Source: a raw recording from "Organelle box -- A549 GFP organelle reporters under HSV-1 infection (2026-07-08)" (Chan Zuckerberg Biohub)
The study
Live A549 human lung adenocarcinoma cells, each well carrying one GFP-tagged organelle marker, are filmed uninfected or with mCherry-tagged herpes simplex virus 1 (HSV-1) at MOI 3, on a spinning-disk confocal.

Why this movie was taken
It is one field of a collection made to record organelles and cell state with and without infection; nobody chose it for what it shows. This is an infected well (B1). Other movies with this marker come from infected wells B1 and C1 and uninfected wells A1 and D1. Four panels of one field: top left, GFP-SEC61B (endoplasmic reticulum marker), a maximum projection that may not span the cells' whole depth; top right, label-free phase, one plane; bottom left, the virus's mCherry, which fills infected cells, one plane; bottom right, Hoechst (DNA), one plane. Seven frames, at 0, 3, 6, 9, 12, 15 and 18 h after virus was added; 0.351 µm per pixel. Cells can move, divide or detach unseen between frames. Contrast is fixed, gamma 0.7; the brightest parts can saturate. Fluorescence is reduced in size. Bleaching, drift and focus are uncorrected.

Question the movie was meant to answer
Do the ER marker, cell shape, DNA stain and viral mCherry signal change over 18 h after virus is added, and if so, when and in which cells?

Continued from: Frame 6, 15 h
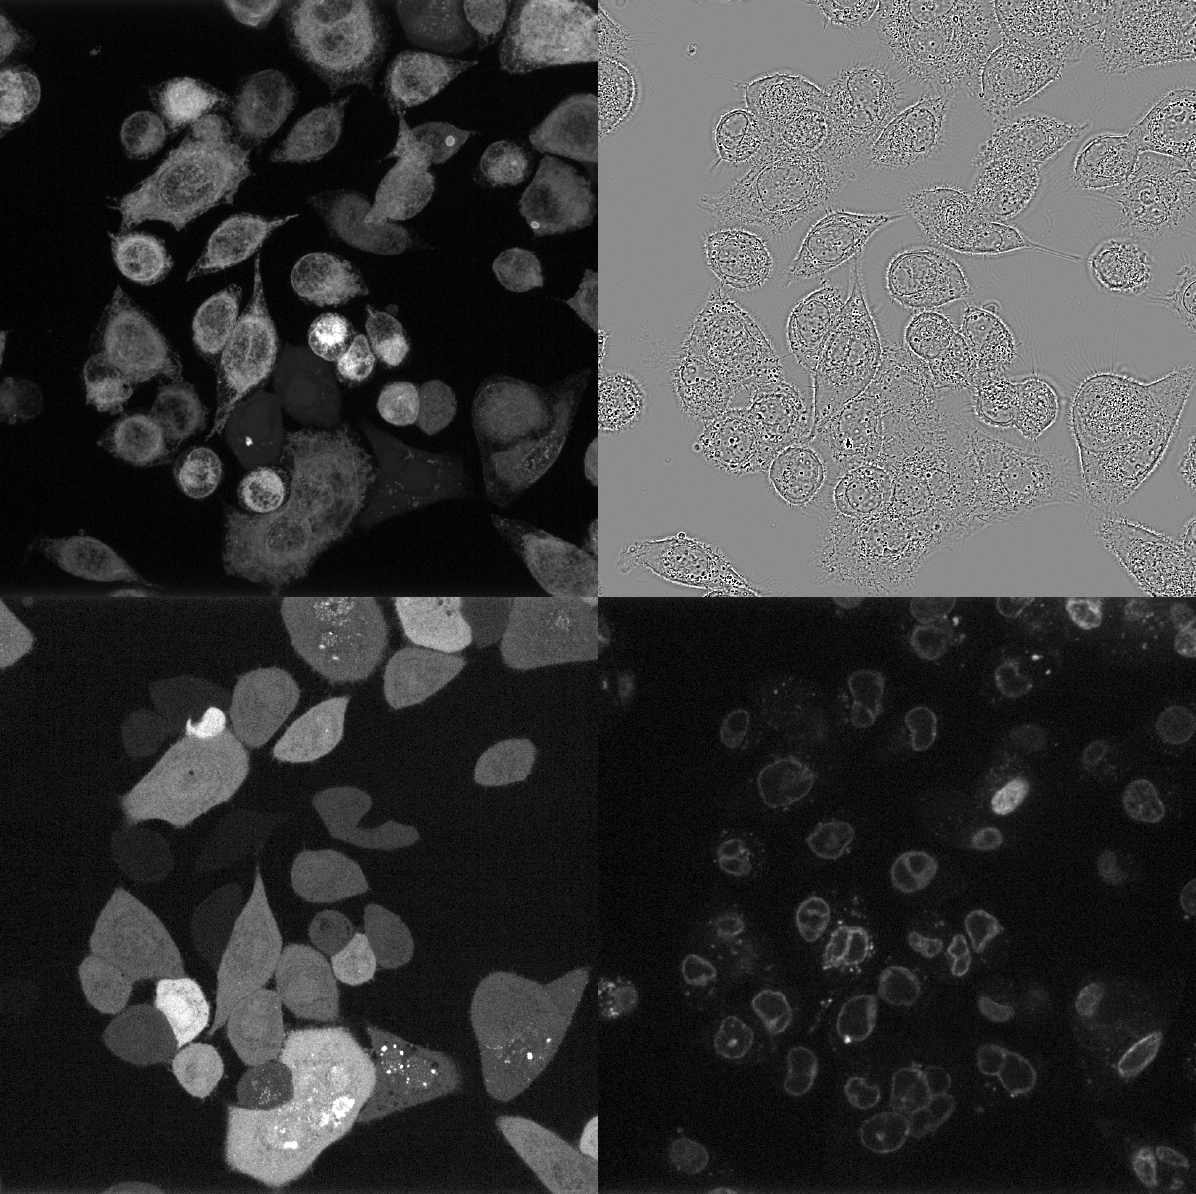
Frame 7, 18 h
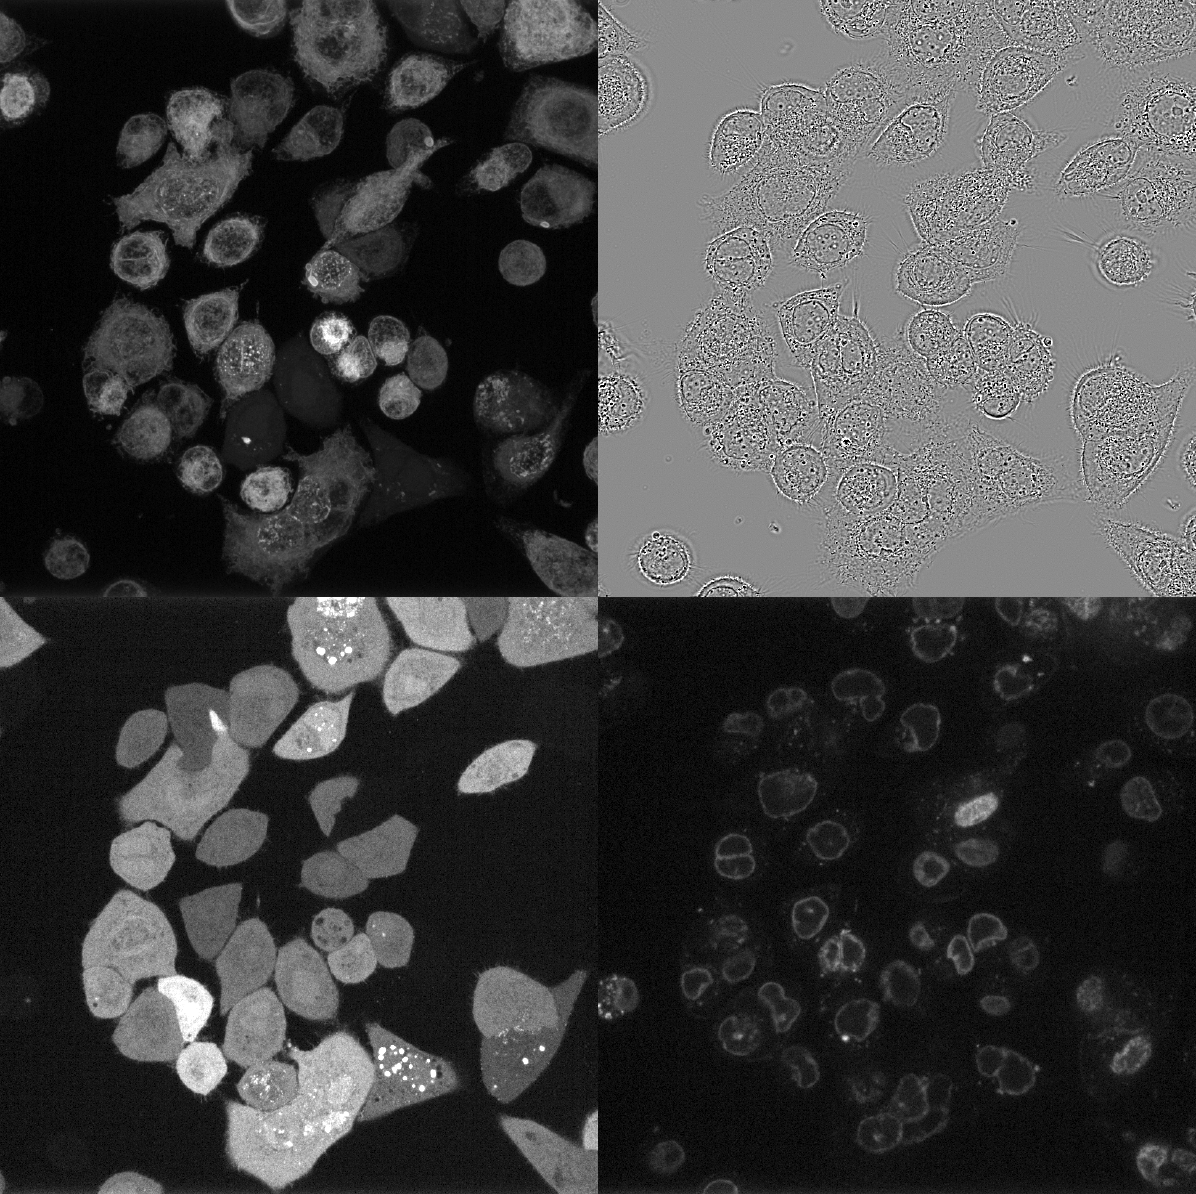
Viral expression has advanced again, while SEC61B is becoming more clearly reorganised around nuclei. Five cells that were barely positive along the island's left side and centre at 15 h are now moderately mCherry-positive, narrowing the spread in infection timing. Several upper-right cells remain dark or barely detectable, as does the cell with the bright, compact nucleus, which may be uninfected rather than stressed.

The nuclear SEC61B change that began in a few cells has spread: the syncytium, both paired cells and several other positive cells now show sharper nuclear outlines or coarse puncta over nuclei. Other infected fields show the same, and uninfected ones do not, so it probably belongs to late infection. Nuclear-membrane folding is one candidate, known from HSV-1 lacking the Us3 kinase (PMC6681629), though a projection cannot separate it from ER above the nucleus. One SEC61B-bright cell has enlarged mCherry-excluding voids, probably vacuoles or packed ER.

The paired cells again differ in mCherry across a sharp border, confirming that they remain separate. The first cell to express mCherry is now a bright sliver in the imaged plane, covered or displaced by its neighbours; lysis is not shown.

Two elongated positive cells have shortened. A spindle cell outside the island has rounded with only a trace of mCherry, so rounding can come well before strong expression.

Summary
HSV-1 turns the nucleus into its replication site and uses ER and nuclear membranes for glycoproteins and egress. At 0–3 h these A549 cells spread, moved and divided without detectable viral expression. By 6 h many had contracted, drawing in their SEC61B-labelled ER, while only two cells, one rounded and one spread, were faintly mCherry-positive. By 9 h at least ten more were expressing mCherry, and by 15–18 h most of the main island was positive, though several upper-right cells stayed dark. Staggered first-round infection fits this spread; later transmission may have added to it. From 9 h, and widely by 12–15 h, host DNA lay in rims around dark nuclear interiors, probably displaced by replication compartments. A broad multinucleate cell seen from 9 h is probably a syncytium of two binucleate cells, although its formation fell between frames. From 15 h, and more widely at 18 h, SEC61B outlined some nuclei sharply and formed puncta over others. No general lysis was visible; some contracted cells re-spread.

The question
The movie answers largely, once set beside uninfected wells. Viral mCherry clearly rises: two cells at 6 h, at least a dozen at 9 h, most of the main island by 15–18 h. Hoechst changes from filled nuclei at 0 h to rims by 15 h; uninfected nuclei dim but stay filled, and one mCherry-dark cell here keeps a bright, filled nucleus, so bleaching or field-wide defocus alone cannot explain the rims. Cell-covered area falls from about 59% to 50% by 6 h and 37% by 18 h, before most mCherry and also in dark cells, whereas it rises in uninfected fields. SEC61B first follows cell shape, forms caps and rings at 6–9 h and puncta over nuclei from 15 h. Contraction and nuclear ER changes therefore track infected wells, but no frame links contraction to infection in individual cells.

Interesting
Contraction preceded most detectable mCherry, and some cells re-spread by 15 h. Three infected fields contracted and three uninfected fields did not, so an early response to virus or inoculum is likelier than general culture stress. The sequence is secure, its cause is not. Test UV-inactivated virus and virus-free inoculum, with faster imaging and an actin reporter.

SEC61B puncta appeared over nuclei in several mCherry-positive cells, first in one of a pair beside the island at 15 h, then in others including the elongated cell in the island's centre at 18 h. They might be nuclear-envelope folds or invaginations linked to egress, or ER above the nucleus. They recur in other infected fields and not in uninfected ones; what they are remains unsure. Use z-stacks with lamin staining, electron microscopy and an egress-defective mutant.

Large mCherry puncta grew in a few cells, strikingly in one faint-SEC61B cell, between 12 and 18 h. Lysosomal or autophagic accumulation of the reporter, or aggregation, is plausible; autofluorescence alone is unlikely, since uninfected cells lack them. Their growth is clear, their identity is not. Test with LAMP1 or LC3 markers, bafilomycin and virus lacking mCherry.

